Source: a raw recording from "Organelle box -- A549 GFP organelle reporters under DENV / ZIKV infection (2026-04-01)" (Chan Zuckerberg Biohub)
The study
Live human lung adenocarcinoma A549 cells, each well carrying one GFP-tagged organelle marker, were imaged in 3D every 6 h in uninfected, Dengue-virus and Zika-virus wells, two wells each. For this marker there are 18 dengue, 17 Zika and 18 uninfected fields.

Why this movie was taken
It is one field of dengue well A4 in that collection, not chosen for what it shows. Left: GFP-tagged SEC61B, a marker for the endoplasmic reticulum, as the archive's maximum projection, which may not span the cells' whole depth; gamma 0.7, fixed contrast, brightest parts can saturate. Right: label-free phase of the same field, one plane, reconstructed from brightfield. Four frames at 0, 6, 12 and 18 h after the first; filming began a few hours after virus was added, exact delay and dose not given. Scale 0.352 µm per pixel. No channel reports which cells are infected. Cells can move, divide or detach unseen between frames. No correction for bleaching, drift or focus was added.

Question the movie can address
Over 18 h in a dengue-exposed well, what, if anything, changes in the SEC61B signal and in the cells' appearance, and does it differ from uninfected fields?

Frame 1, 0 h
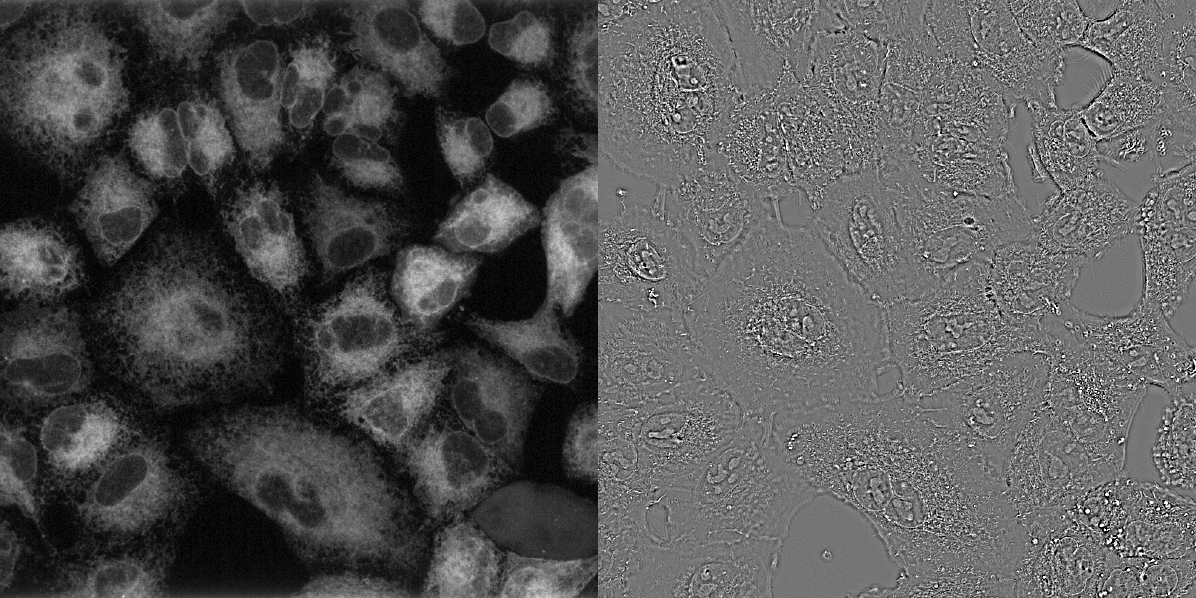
The endoplasmic reticulum (ER) of these A549 cells is one continuous membrane, running from the nuclear envelope through dense perinuclear ER into peripheral tubules. SEC61B is a tail-anchored subunit of the Sec61 translocon, the channel that threads newly made secretory and membrane proteins into the ER, so its GFP tag outlines this membrane. Dengue depends on the same organelle: in other work, its polyprotein is inserted there, and its proteins remodel ER membrane into replication vesicles and convoluted membranes, usually over many hours. Single vesicles are too small to resolve here, so the movie can reveal only larger-scale reorganization, and nothing marks which cells are infected.

At this first time point the ER looks largely ordinary. SEC61B rims the nuclei, is strongest beside them and thins into a lacy network at the edges of well-spread cells. Brightness differs between neighbours, probably through differing tag expression and cell thickness. Several cells hold lobed or multiple ER-rimmed nuclear compartments; this early, such irregularity more likely belongs to the aneuploid line than to the virus. In phase, the cells are flat, granular and attached, with a few gaps in the layer. No obvious infection-like change is visible, though early infection could be silent.

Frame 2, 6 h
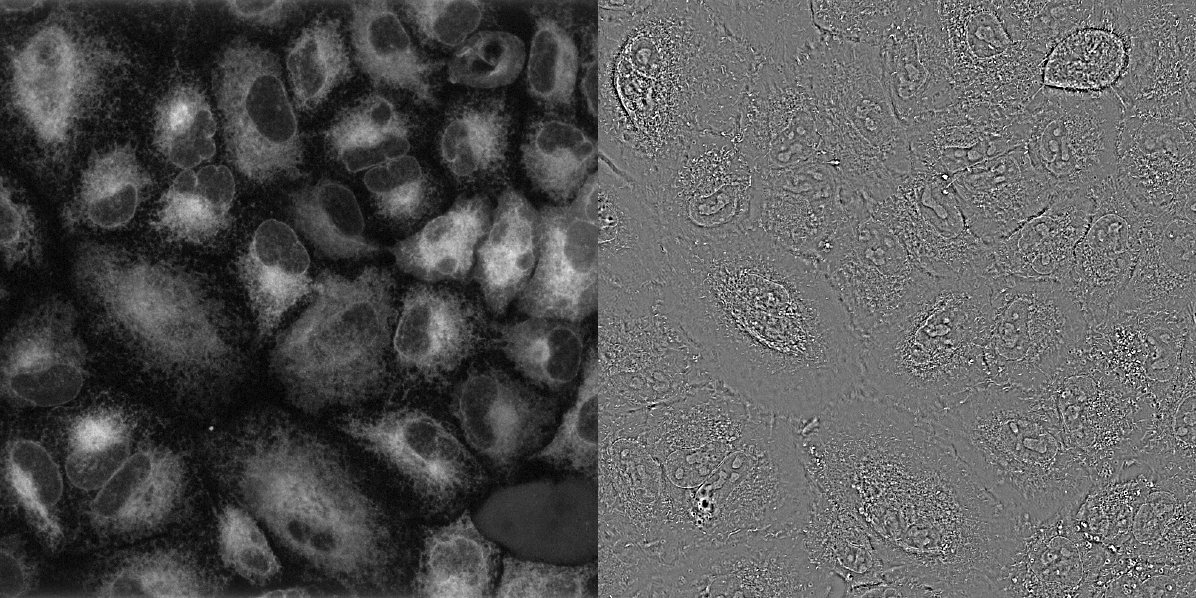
Over these 6 h, the ER in a subset of cells has become more polarized: SEC61B gathers into a mass on one side of the nucleus, and in a few cells the nucleus is indented where the mass lies. A few cells already had one-sided ER at 0 h, so this is an increase rather than a new state. Dengue is known from other work to gather remodelled ER near the nucleus (PMC10754076), so early replication is possible. It is not needed, though: uninfected cells at the same stage also carry broad ER caps beside indented or lobed nuclei, as cells do when they pack more densely or crowd ER around the centrosome and Golgi. Most masses here still grade into the surrounding network, and the sharply bounded, bright foci that would set this field apart from uninfected ones are rare.

The nuclear envelopes stay sharply rimmed and many cells keep lacy peripheral tubules, so the ER has not generally fragmented. The cells have also moved and spread, closing most gaps in the layer. One has rounded up, with an ER-poor zone inside an ER rim, probably in mitosis. Widespread cell death is not evident.

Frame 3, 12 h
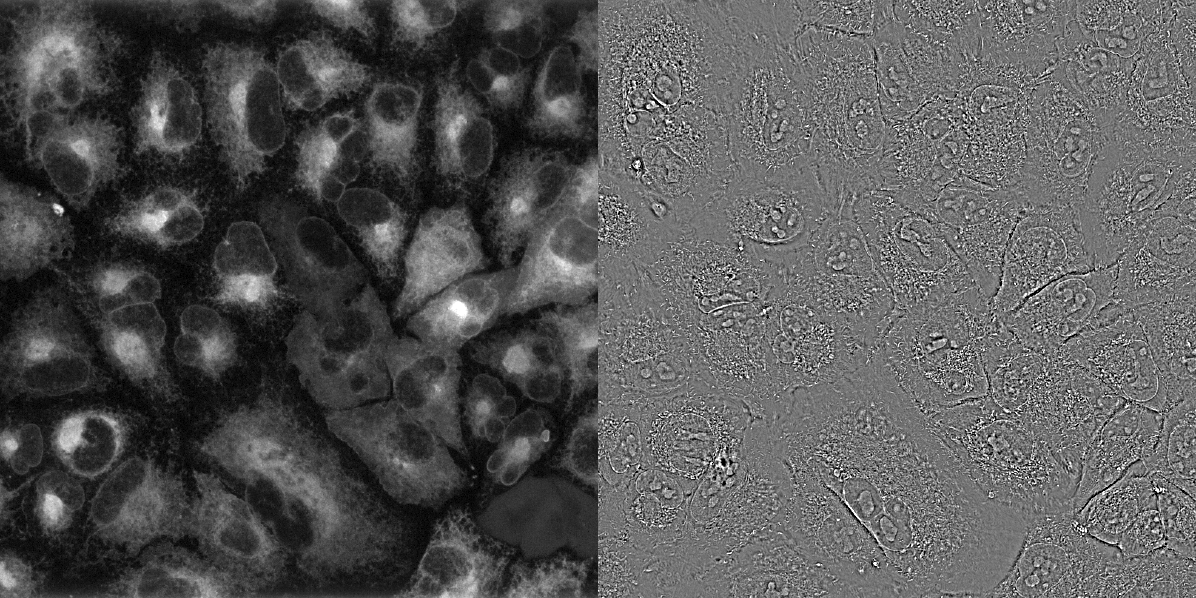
Two ER states now stand out. In many cells SEC61B has condensed from a broad one-sided cap into a smaller, brighter mass, roughly 5 to 10 µm across, against the nucleus, often in a notch or between nuclear lobes, with lacy tubules still reaching outward. Such sharply bounded foci have multiplied since 6 h, whereas uninfected fields at the same time keep broad, graded caps with almost none, so this state goes with the infected wells. It resembles the compact juxtanuclear viral compartment described for Zika and dengue, which also dents the nucleus (PMC8699624). Accumulated viral membranes and proteins probably draw ER together there; nothing here shows viral proteins. Lobed nuclei alone are weaker evidence, because uninfected cells have them too.

A central cluster shows something different: SEC61B is dim and smooth, filling the cells to sharp borders, with little network and only faint nuclear rims. At least one cell there was already dimmer than its neighbours, so the loss of texture is the newer feature. Some of these cells keep a faint spot beside the nucleus, and a large cell at the field's edge looks similarly smooth, so the two states are not exclusive. Some tag may have left the ER membrane, through failed tail-anchor insertion or proteolysis, or the ER may have broken into unresolvably fine pieces. The nuclei remain darker than the cytoplasm, which argues against purely free GFP. These cells stay attached and flat in phase, so overt death is unlikely.

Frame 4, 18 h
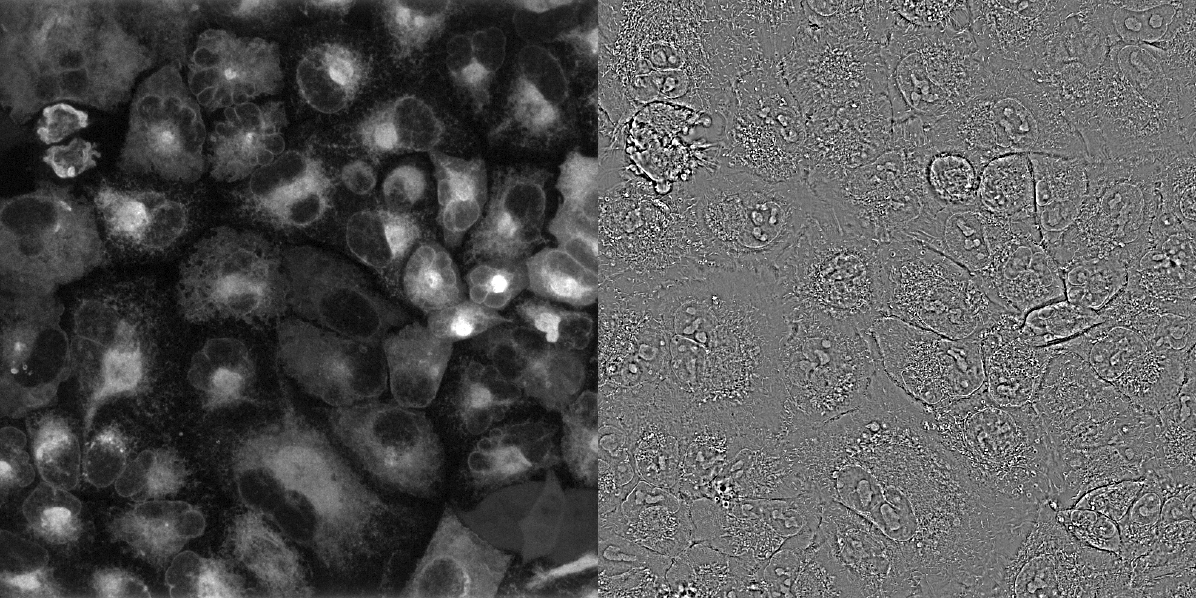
More cells now combine both ER states, and smooth SEC61B signal has spread well beyond the central cluster. Near the top, several cells keep a bright juxtanuclear focus and thin nuclear rims while the rest of the cytoplasm is nearly featureless, so condensation and network loss may be stages of one process. A very large multinucleate cell beside them has changed most clearly: its lacy periphery of 12 h is now an even haze, brighter there than the network was, as if SEC61B had redistributed outward rather than faded. Some nuclei are split into petal-like lobes around the focus. Centrosome-directed pulling on a weakened envelope could cause this, as could failed mitosis leaving micronuclei; uninfected nuclei are also often lobed by this time, but around broad, lacy ER, so the ER mass need not be what deforms them.

The central smooth cells, apparently the same ones, are still flat and attached after 6 h, so that state is not promptly lethal. Elsewhere, SEC61B has collapsed into two shrunken, crumpled bodies where phase shows blebbing, probably apoptosis; another cell has rounded up, and bright, compact cells to the right may be contracting. An uninfected field also holds shrunken, bright cells by this time, so a few such cells need not be virus-induced. Many other cells keep peripheral tubules. Compact foci remain many here and rare in uninfected fields, which fits advancing dengue infection, uneven between cells; without infection labelling, no single cell can be called infected.

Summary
SEC61B belongs to the ER channel that threads new secretory and membrane proteins into the ER. Dengue uses the same membrane, in other work, to make its polyprotein and build replication sites. At 0 h most cells had a broad, lacy ER continuous with a rimmed nuclear envelope. By 6 h more cells held their ER to one side of the nucleus, as uninfected cells also do, while the layer closed gaps and one cell rounded, probably in mitosis. By 12 h many cells had a compact juxtanuclear SEC61B mass, often beside an indented or lobed nucleus, and a central cluster had dim, smooth signal. By 18 h smooth signal had appeared in more cells, including a very large multinucleate one whose lacy periphery had become an even haze; some smooth cells also kept a juxtanuclear focus between petal-like nuclear lobes. Two bodies had collapsed, probably by apoptosis, but most cells stayed attached. Viral remodelling plausibly gathers ER inward and later disrupts the network or the tag's anchoring; the movie does not show that mechanism.

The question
Yes for the compact ER masses; less surely for the rest. By one automated count, sharp juxtanuclear foci in this field went from 1 and 3 (0 and 6 h) to 17 and 25 (12 and 18 h, a few of the last being dying cells). Two other dengue fields, one from each dengue well, rose alike to 25 and 20, and a Zika field to 22, while one field from each uninfected well stayed at 0 to 3 throughout. The uninfected fields were sparser, but a dengue field with similar cover gained foci too, so crowding is an unlikely cause. One-sided ER and lobed nuclei also occur in uninfected cells and do not by themselves mark infection. Smooth signal with sharp borders looks commoner in the virus fields late on, but a simple texture measure did not separate the fields, so that difference rests on the eye. Cell appearance changes less: phase shows a mostly intact layer, with clear blebbing only at 18 h, and shrunken, bright cells also occur in an uninfected field. The ER therefore reorganizes before any widespread death. Fields of one well are not independent, only two wells per condition exist, no marker links either state to infection in a given cell, and movement over 6 h gaps makes many individual histories uncertain.

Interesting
1. A dim, even patch at the lower right persists from 0 to 18 h. Phase shows that it is several adjoining cells, not one, and their nuclei are nearly as bright as their cytoplasm. Similar cells at similar brightness occur in both uninfected fields from the start, so they are probably cells without the tag, seen by autofluorescence, or cells with soluble GFP; they are not late infection. They differ from the smooth central cells, whose nuclei stay dark. Confidence is high that virus is not required, low on the cause; image unlabelled parental A549 cells at the same settings and blot for free GFP.

2. Petal-like nuclei surround the ER focus at 12 and 18 h. Lobing itself is common in uninfected cells, so the unusual feature is the arrangement around a sharp focus. In other work the Zika compartment sits at the centrosome and bends the nucleus, dengue serotype 2 forms a similar compartment more slowly, and microtubules organize it (PMC8699624), yet its movement over short times did not need microtubules (PMC10754076). Pulling from the centrosome or mitotic failure could both produce petals. The cause is uncertain; image DNA, lamin and centrosomes every few minutes, with and without nocodazole or dynein inhibition.

3. Very large cells do not share one fate. The giant binucleate cell at lower centre gathers brighter ER along its nuclei by 12 h and holds a broad, smooth cap there at 18 h without a sharp focus, while the large multinucleate cell at upper left shows a bright arc of ER at 12 h and loses its visible network by 18 h. Size alone therefore does not protect a cell; time of infection may matter more. Confidence is low with two cells; relate cell size to viral RNA and ER condensation across fields.

